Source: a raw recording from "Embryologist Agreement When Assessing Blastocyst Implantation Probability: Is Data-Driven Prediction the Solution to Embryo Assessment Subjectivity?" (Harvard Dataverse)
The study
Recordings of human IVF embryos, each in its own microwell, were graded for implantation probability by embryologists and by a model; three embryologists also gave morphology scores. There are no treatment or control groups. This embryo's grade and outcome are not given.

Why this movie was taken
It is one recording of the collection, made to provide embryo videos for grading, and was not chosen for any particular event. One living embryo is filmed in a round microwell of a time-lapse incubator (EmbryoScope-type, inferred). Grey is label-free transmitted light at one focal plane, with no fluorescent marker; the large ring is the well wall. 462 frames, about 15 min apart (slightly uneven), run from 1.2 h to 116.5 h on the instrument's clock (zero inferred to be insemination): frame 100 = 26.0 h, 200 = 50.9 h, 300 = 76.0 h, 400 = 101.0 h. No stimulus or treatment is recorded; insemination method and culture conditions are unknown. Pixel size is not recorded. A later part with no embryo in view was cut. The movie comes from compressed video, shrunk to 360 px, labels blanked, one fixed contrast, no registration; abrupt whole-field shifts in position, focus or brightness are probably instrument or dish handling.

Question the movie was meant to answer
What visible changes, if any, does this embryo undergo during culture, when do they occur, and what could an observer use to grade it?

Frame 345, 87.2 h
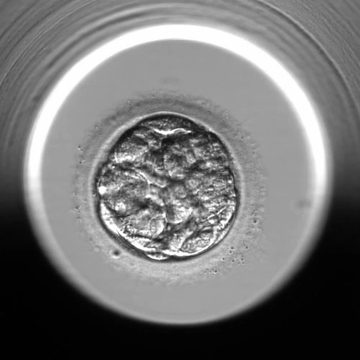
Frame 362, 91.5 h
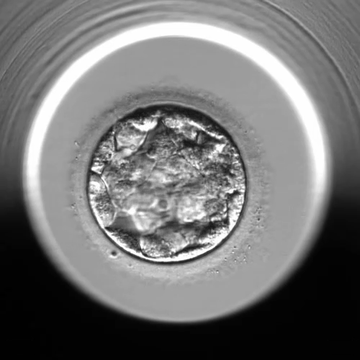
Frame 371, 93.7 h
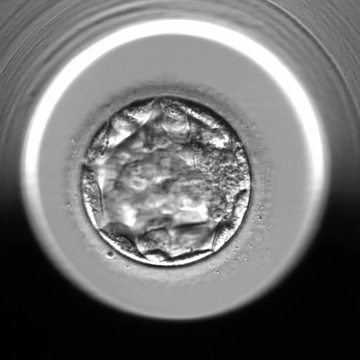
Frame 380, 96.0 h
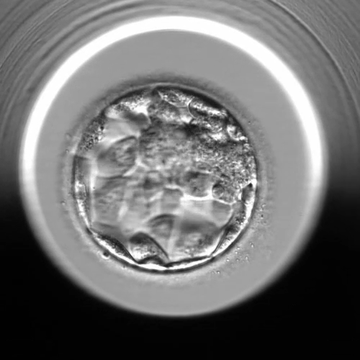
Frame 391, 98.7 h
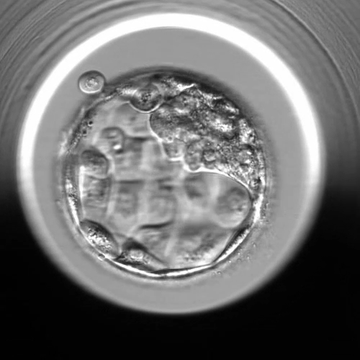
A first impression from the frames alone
The sector that transiently let go and blebbed in the morula is about the same sector where the blastocyst later herniates. Seen: at 76.7 h a clear bleb and a protruding vacuole-bearing lobe lie along one arc of the perivitelline space. At 98.7 h the first sphere outside the zona lies at nearly the same angle from the embryo centre. A small particle outside the zona keeps its place across the interval, so the zona probably did not turn much. Inference: a local zona weakness or loss of confinement may already have favoured protrusion there about 20 h before herniation, or the cells of that sector may have had a weak cortex and later became leaky trophectoderm. The notes treat the two events separately. One match in a single embryo could be chance, and cells may have moved within the zona.

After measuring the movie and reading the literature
Early bleb and later hernia share a sector
In one IVF embryo a short-lived bleb lies at the same place on the shell where a bulge squeezes out about 22 hours later, but eight other bulging sites led to no exit, so the match may well be chance and a weak spot is not shown.

What could not be tested comes first: a blind comparison of bleb and hernia angles over many embryos, other focal planes, and following the cells through cavitation. The cause is therefore open, and the statement below concerns one embryo.

While compacting, at 76-77 h (frames 301-306), this embryo swelled a smooth, clear bleb at the upper left, beside a vacuole-bearing lobe, and took it back within about an hour and a half. About 22 h later, at frame 388, the first sphere appeared outside the zona on the same side. Four particles on the zona show about 20% expansion and only 0.4-2.0 degrees of in-plane turning, with residuals of about 3 degrees. Mapped back, the exit lies at -128 to -136 degrees, inside the bleb's arc of -150 to -115. The reader's angular match is real, in consecutive unaveraged frames.

A weak spot does not follow. Nine protrusion arcs can be listed between frames 278 and 340; one contains the hernia angle and eight do not. Of five smooth ones, four led to nothing. Together the nine cover 79% of the circle, the smooth five 44%, though they were listed with the hernia angle known. Retraction from the zona was deepest on the right (17.2 px on average at frames 283-312, against 5.4 px at the hernia sector), where nothing exited, although in the earlier frames the hernia sector was slightly wider. No zona gap shows there before exit in this focal plane.

Against a chance reading, the automatic contour measure is not robust. It gives 16-54% coverage with everything included and only 3-27% when the jittering right side is left out, and it misses smooth blebs lower down. Chance overlap is thus likely by the hand list but not established.

Whether the same cells were involved is unknown; the interior may have turned about 25 degrees, on weak correlations. An injection hole could explain the exit by itself, but orientation could not be carried across the handling jump at 251/252.

Of three other recordings one clearly herniates, DYUM_571, at 111-112 degrees, within a row of lobes at 67-130 degrees but about 20 degrees from an earlier clear lobe. It is compatible; the contour measure failed there. JPDO_1303 lobed in many sectors with no hernia seen.

The record is silent and the paper was not found openly. The nearest paper opened, PMC7015891, covers hatching angle relative to the ICM in mice and notes small trophectoderm projections; no link to morula blebs was found. Verdict: a genuine match in one embryo, more likely chance than mechanism.

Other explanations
(a) Pre-existing zona hole or thin spot (for example an ICSI track) set the exit site independently of the bleb: a possible cause of the hernia that fits the coincidence reading. Not testable: insemination method unknown, and zona orientation could not be carried across the 251/252 handling jump (best correlation 0.18 against 0.89 for the control pair).
(b) A local zona defect favoured both events: about 10%. No visible gap or distinctive texture there (6.6-7.1 against 4.6-12.3 elsewhere, the 12.3 being the particle), but one focal plane with oblique shading has little power.
(c) Weak-cortex cells of that sector later became leaky trophectoderm: about 10%. Cells not followed; possible body turn of about 25 deg.
(d) In-plane zona rotation as an artefact: excluded beyond about 3 deg. Tilt out of plane was not measured, though four rim particles stayed visible.
(e) Selection: one match was picked from nine arcs.
The remaining 10% is unassigned.

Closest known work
PMC7015891 (opened, passages), the nearest: hatching-site angle relative to the ICM in 1,827 mouse blastocysts; states that IVF/ICSI embryos hatch either by small trophectoderm projections through the zona or by zona rupture. Same: site as an angle, small projections known. Differs: mouse, ICM as reference; no morula blebs in the passages read.
PMC11839805 (opened, passages): mouse hatching-site preference relative to ICM and gene expression.
PMC5383253 (opened, passages): mouse 8-shaped hatching, site and ICM shape; small zona holes from ICSI or assisted hatching.
PMC13059644 (opened, passages): human time-lapse compaction, collapse and fragmentation against ploidy; no angular site analysis in passages read.
PMC13025827 (not opened; abstract): trophectoderm/ICM herniation through a laser opening.
A search for morula bleb site predicting hatching site found nothing. Left as new: only one tight bleb-to-hernia angular match in one embryo, with no mechanism.

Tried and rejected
Local-std edge detector: failed on zona texture. Darkness-edge detector: jitters on the right with advances up to 34 px that are partly edge jumps, misses smooth bottom and lower-left blebs, and fails at the bottom of DYUM; automatic coverages are therefore not a valid null. Matching zona orientation across 251/252 failed. Zona thin-spot measure inconclusive. Raw frames: no projection; averaging was used only for zona strips. The bleb and sphere are in consecutive unaveraged frames, so compression, averaging or excerpting did not make them. The single focal plane could hide out-of-plane blebs or zona gaps. Choosing nine arcs by eye after knowing the hernia angle is a bias in the 79% and 44% figures.

